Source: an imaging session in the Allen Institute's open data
# One step of a water spout can set off a surge in motor cortex

In a brain-computer interface, cause is meant to run outward: a neuron fires and a machine moves. In this mouse it also ran strongly the other way. One neuron in upper motor cortex controlled a water spout, and now and then a flicker in its signal, probably just measurement noise, nudged the spout forward by less than a millimetre. Within a quarter of a second the surrounding cells were rising. The controlling neuron joined them about half a second later, moved the spout further, and often finished the trial. About half of the rewards followed a surge of activity that began just after a step.

Late in the session, an apparent fault in the equipment stopped most flickers from reaching the spout, and the cortex stopped answering them. That accident helps to separate what this circuit does by itself from what the machine prompts it to do.

## The circuit and the task

The cells lay 125 µm deep in primary motor cortex, near the top of layer 2/3, in a female mouse about 16 weeks old. This layer is a meeting place for touch and movement. In the whisker part of motor cortex, its excitatory and inhibitory cells receive direct input from sensory cortex and thalamus (Goz and Hooks, 2023, eNeuro).

The mouse carried the red calcium indicator jRGECO1a in its neurons, and 20 hand-picked cells were followed at 19 images per second. Noradrenaline axons had also been targeted with a green indicator. The signals here look like those of separate cortical cell bodies, however, and I treat them as such.

One cell was the conditioned neuron. When its brightness cleared a threshold, the spout advanced towards the mouth in steps of 0.68 mm, and the brighter the cell, the faster the steps came. An isolated step followed the signal by about 0.2 s. Each trial began with a tone and the spout's return to its far position. Nine steps within ten seconds made water available. The mouse succeeded on 40 of 88 completed trials over 16 minutes, taking a median of 6.0 s. The conditioned neuron's signal alone reproduces 87 of the 88 outcomes.

Three of the other cells were active mainly after water and are described separately. I call the remaining 16 the neighbours. Activity is given in standard deviations (SD) of each cell's own signal. All measurements come from this one session; other work is named where it is used.

## 1. The conditioned neuron rises with its neighbours, then outruns them

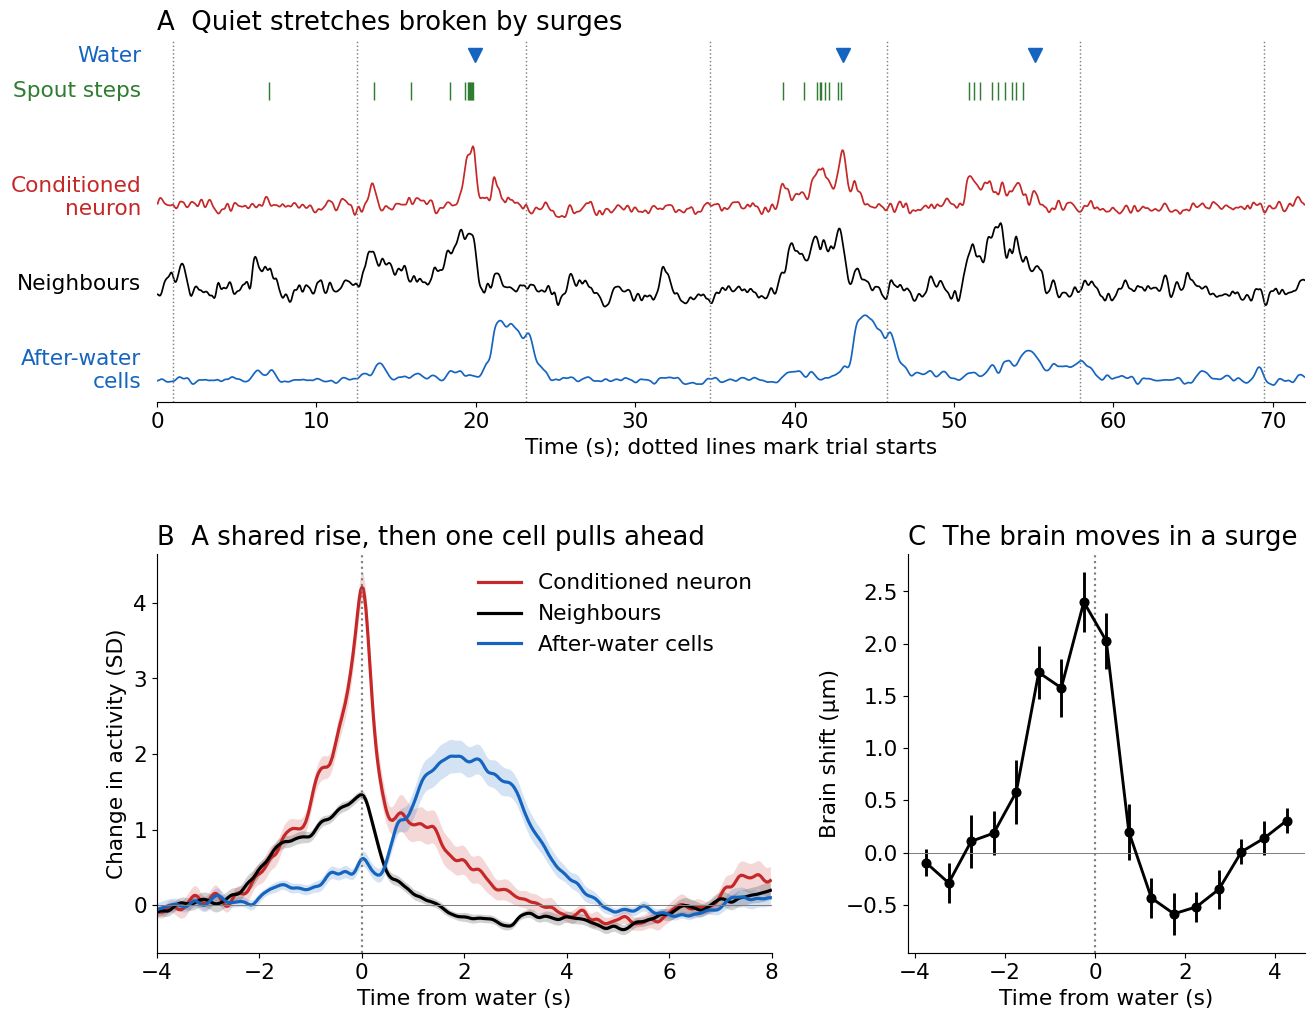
The neighbours alternated between quiet and shared surges of activity (panel A). There were 96 surges, filling about a quarter of the session, and 39 of the 40 rewards came with one of them. Rewarded surges lasted a median of 3.1 s and the others 1.7 s. The spout therefore arrived in a rush, taking seven of its nine steps in the last two seconds.

All 16 neighbours were more active than chance in the second before water, although none was connected to the spout. On average they and the conditioned neuron set off together, and by 1.5 s before water both had risen about 0.9 SD (panel B). The neighbours then crept up to 1.4 SD, while the conditioned neuron shot to 4 SD. The median neighbour thus reached half its peak about 1.5 s before water, and the conditioned neuron only 0.6 s before. Much of that gap is built into the task, since this cell's burst is what brings the water. Across all surges, rewarded or not, it trailed its neighbours by only about 0.2 s.

The mouse acted before the spout had arrived. On 39 of 40 successful trials its tongue touched the spout early, typically by 0.55 s. The conditioned neuron peaked just after arrival, when further activity earned nothing. It then lost about 70% of its rise in half a second, while licking continued. It thus belongs more to the approach than to drinking.

The surges probably accompany a movement of the body. In the second before water the brain was displaced by about 1.8 µm, in the same direction in 37 of 38 measurements (panel C). Movement-related activity is widespread in the mouse brain, especially in motor regions (Wang and colleagues, 2025, Nature Neuroscience). My guess is that the mouse braced or reached towards the spout, and that the conditioned neuron fires hardest late in that action.

The displacement does not seem to create the signal. Somewhat smaller shifts during quiet periods changed the conditioned neuron's brightness by less than 2%, whereas it roughly doubled before water. Glow from surrounding fibres is a more serious concern for the faintest neighbours, whose rises were only a tenth or so of the conditioned neuron's. If the dimmest signal is taken to be pure glow, nine of the other 15 neighbours still rise clearly above it.

## 2. A single step of the spout can start a surge

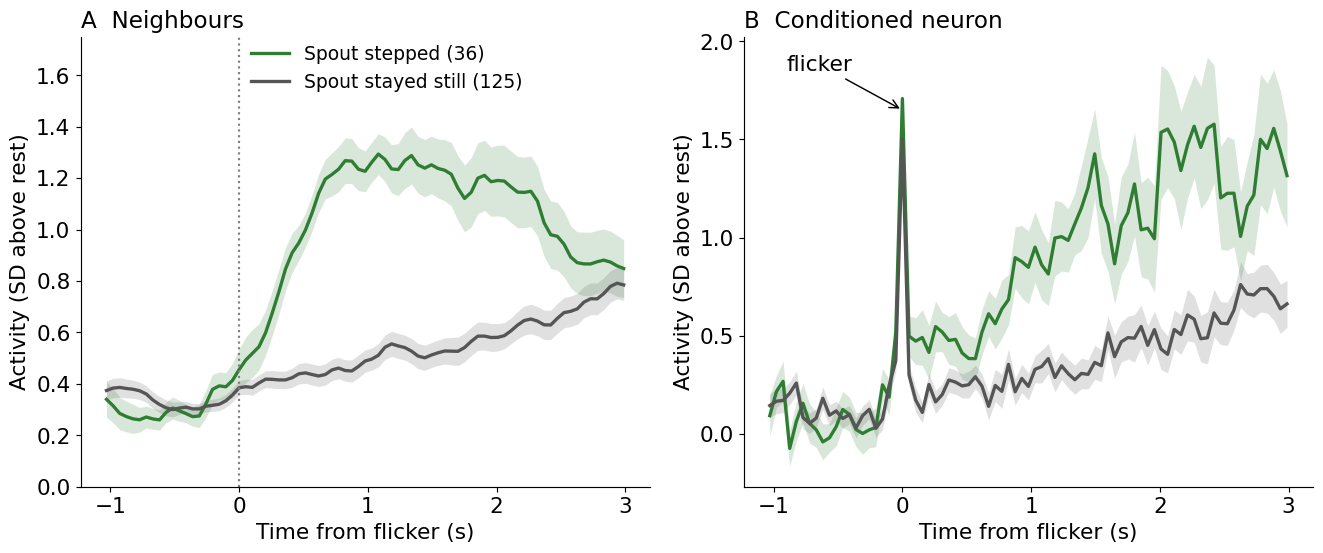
Even in quiet periods, the conditioned neuron's signal sometimes jumped close to threshold for a single image. These flickers mostly lacked the slow decay of a calcium event, and other cells flickered about as often. Most were probably noise in the light measurement, though some may have contained a spike. Some tipped the spout into a step and others just failed to, which comes close to a randomised experiment.

After 36 flickers that moved the spout, the neighbours rose by 0.78 SD. After 125 slightly smaller flickers that did not, they rose by 0.12 SD (panel A). A surge began within a second in 61% of the first group and 14% of the second. The difference held after allowing for flicker size, preceding activity and time in the session. One step was enough: when no second step followed within a second, the rise was still 0.73 SD.

The cells answered at different speeds. The quickest reached half their response about 0.15 s after the step, the neighbours as a group at 0.25 s, and the conditioned neuron at about 0.8 s. Between 1 and 2.5 s after the flicker, the conditioned neuron stood at 1.2 SD if the spout had moved and 0.4 SD if it had not (panel B). Water followed within four seconds in 39% of cases against 13%. Leaving out the last three minutes, when the equipment changed, narrows that contrast to 39% against 20%. A step thus brought water sooner, but before that change its effect on winning the trial at all was within chance (50% against 38%).

The likely mechanism is a positive feedback loop that runs through the outside world. The mouse feels or hears the step, fast cells respond, the mouse moves, and the conditioned neuron is recruited and produces more steps. In the published version of this task, a pole on the spout lets the whiskers sense its approach (Daie and colleagues, 2026, bioRxiv preprint). Whisker input is thus a plausible route, but sound or a jolt of arousal could also contribute. Sensory feedback is known to matter in another mouse interface, where control of a visual cursor depended on it (Clancy and Mrsic-Flogel, 2021, Neuron).

The cortex did not always need a prompt. Of the 39 rewarded surges, 19 began within 0.6 s after a step, a window that covers only about 5% of quiet time. Three began at trial start. The other 17 had no evident trigger and may have been the mouse's own initiative.

## 3. When flickers stopped moving the spout, the neighbours stopped answering

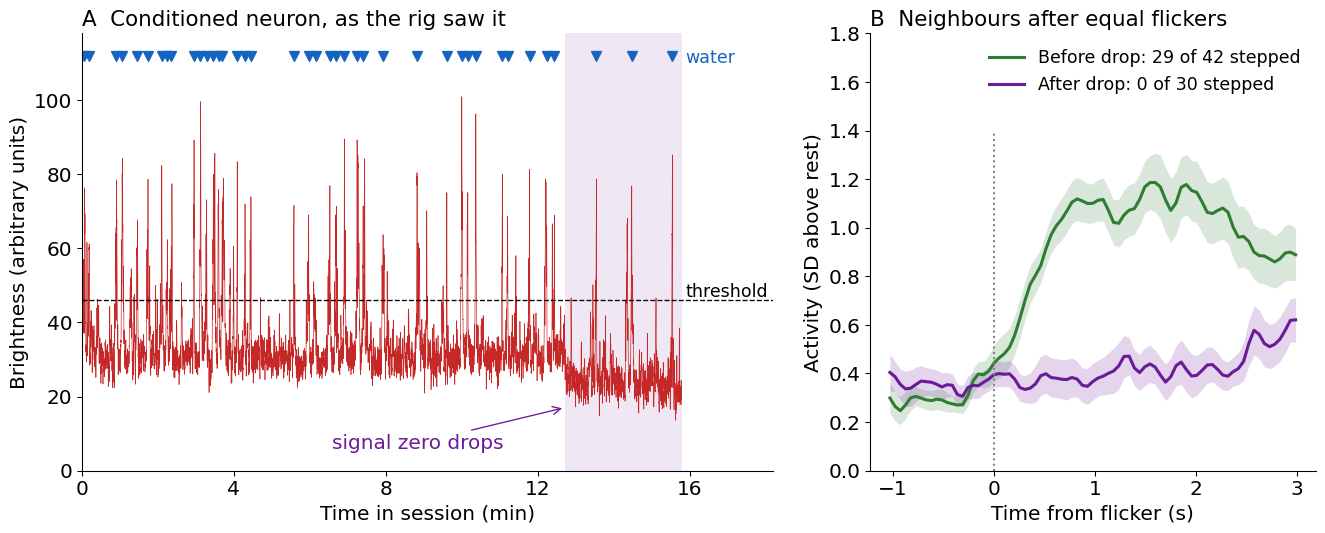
At 12.7 minutes, all 20 signals dropped by about seven brightness units from one image to the next, and stayed down. Bright and dim cells lost similar amounts and the noise did not shrink, which points to a shift in the detector's electronic zero. The threshold stayed where it was, so the conditioned neuron now had 45% further to climb from rest (panel A, where smoothing hides the flickers).

Before the drop, 29 of 42 flickers in a range around threshold moved the spout, and the neighbours rose by 0.66 SD on average. Afterwards, none of 30 flickers of the same true size moved it, and the neighbours rose by 0.02 SD (panel B). The circuit had not simply become unresponsive. Five steps still occurred from quiet after the drop, and they raised the neighbours by 0.79 SD, much as earlier steps had. Trial start also roused them as strongly as before. The response depended on the spout moving, and the flicker alone did almost nothing.

Steps arising from quiet fell from 8.0 to 2.7 per minute of quiet time. Success fell from 37 of 72 trials to 3 of 16. Surges continued at nearly the old rate, about six per minute, but few grew into a reward. Replaying the late activity with the old zero restored rescues at most one trial. The large bursts were mostly absent, so the failure was more than a matter of good bursts falling slightly short.

It is tempting to conclude that the mouse failed because it lost its prompts. That remains a guess. Performance was already slipping, and the further fall from the preceding 32 trials could be chance (p = 0.20). Fading thirst could explain it too.

## 4. Trial start rouses the neighbours but seldom leads to water

The signal meant to start the mouse working was a poor trigger. The tone and the spout's return did reach this circuit, and nine of the 20 cells responded reliably. The conditioned neuron responded weakly at most. From quiet after a failed trial it rose by 0.3 SD, no more than background glow could supply.

Twenty surges began within a second of trial start, and only 3 ended in water. Of 33 surges that began just after a forward step, 19 did (p = 0.004). The size of the first response explains little of this. After a failed trial, trial start raised quiet neighbours by 0.61 SD, not far below the effect of a step. Yet one to two and a half seconds later the conditioned neuron stood at only 0.35 SD, against 1.2 SD after a step.

Even here the spout's movement may have mattered. On nine occasions it had never left its far position, so the tone came alone, and the neighbours rose by 0.3 SD against 0.7 SD when it had to return. The mouse may also have been less alert after such idle trials.

The conditioned neuron's weak response may be by design, since experimenters in this task choose cells that respond little to trial start (Daie and colleagues, 2026). The spout also has furthest to travel at that moment. Still, a general rousing of the neighbours was seldom enough to drive this cell to a full burst. I suspect that an approaching spout, which predicts water, calls up a particular action that the tone and a retreating spout do not.

## 5. Three cells answer water almost twice as strongly after a dry spell

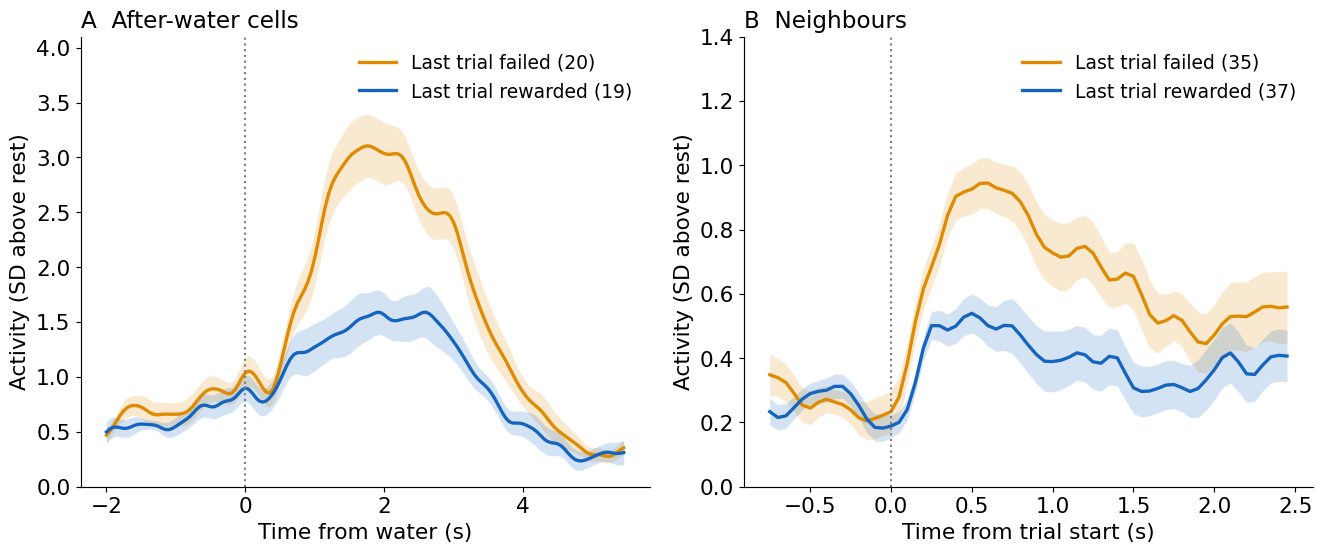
As the surge collapsed, three other cells took over. They reached half their peak about 0.5, 0.8 and 1.1 s after water, and peaked at 1.5 to 2 s. Licking alone does not appear to drive them. They were still near their peak after the last tongue contact. After seven bouts of licking that brought no water they reached only 0.3 SD, against 2.1 SD after water, although those dry bouts were short.

Their response varied with what had gone before (panel A). It averaged 2.7 SD when the previous trial had failed and 1.45 SD when it had been rewarded (20 and 19 rewards; p < 0.001 against shuffled trials). The mouse licked equally in the two cases, 13.9 and 13.6 times in the two seconds or so for which licks were recorded. The neighbours were also equally active during drinking. The difference was of similar size in both halves of the session. The three cells showed ratios of 2.3, 1.8 and 1.5, the last too variable to be convincing alone.

Posture may contribute, because the response also varied with the brain's position during drinking. Allowing for position, licking, preceding activity and elapsed time left at least three quarters of the difference intact.

Other work has found signals of trial outcome in mouse motor cortex, with a trace that carries into the next trial (Levy and colleagues, 2020, Neuron). These cells could similarly report water that is better than recently expected. A simpler mechanism fits just as well. Consecutive rewards came 6 to 13 s apart, whereas rewards separated by a failure came 17 to 68 s apart. A response that tires and recovers in roughly 15 s would give the same result, and indeed longer waits within the second group added nothing. Unrecorded mouth movements, such as swallowing, are a further possibility.

## 6. Water quiets the neighbours and blunts the next trial start

After water, the neighbours fell into a lull. Between two and six seconds after reward, surges filled only 10% of the time, against about a quarter overall, and 14 of the 16 cells were below their average activity. The group took about seven seconds to regain its usual level. This was more than the pause that follows any surge. A new surge began within four seconds of 20% of rewarded surges and 56% of unrewarded ones.

One bright neighbour shows how deep the lull could be. It produced 8.5 large calcium events a minute, and twice that rate just before water. Between one and four seconds after reward it produced 3 events where its average rate predicts 17, and several other neighbours fell about as far. These cells may follow movements that stop during drinking, or they may be inhibited while the after-water cells are active. The spout also gives no prompts while it rests at the mouth.

The lull carried into the next trial (panel B of the last figure). From equally quiet starting points, the neighbours answered trial start with 0.23 SD after a reward and 0.61 SD after a failure (p < 0.001). This happened even though the spout had further to retreat after a reward. A mouse still occupied with its drink, only three seconds after water, is probably harder to rouse.

The lull had no evident lasting cost. A forward step later in the trial raised the neighbours equally after a reward and after a failure (0.78 and 0.77 SD). Success was also similar, at 49% and 42%.

## 7. The conditioned neuron showed no clear learning

In published sessions of this task, the conditioned neuron on average doubles its activity within 40 trials, while most surrounding cells change little (Daie and colleagues, 2026). That did not happen here. Its mean activity was 0.67 SD in the first 20 trials and 0.44 SD just before the equipment changed, with no reliable trend across trials. The mouse won 24 of its first 40 trials and 13 of the next 32, and successful trials became no faster.

One measure did point upward: the burst just before water grew modestly across rewards (rank correlation 0.36). That trend was no longer reliable without the last three rewards, which had to clear the higher effective threshold.

The mouse's stage of training is not recorded, but it succeeded and licked ahead of the water on its very first trial, so it probably knew the task. My reading is that it brought an existing response to the approaching spout, and that this response happened to include the chosen neuron. That was enough for water on about half of the trials, with no clear sign that the circuit learned to favour the neuron.

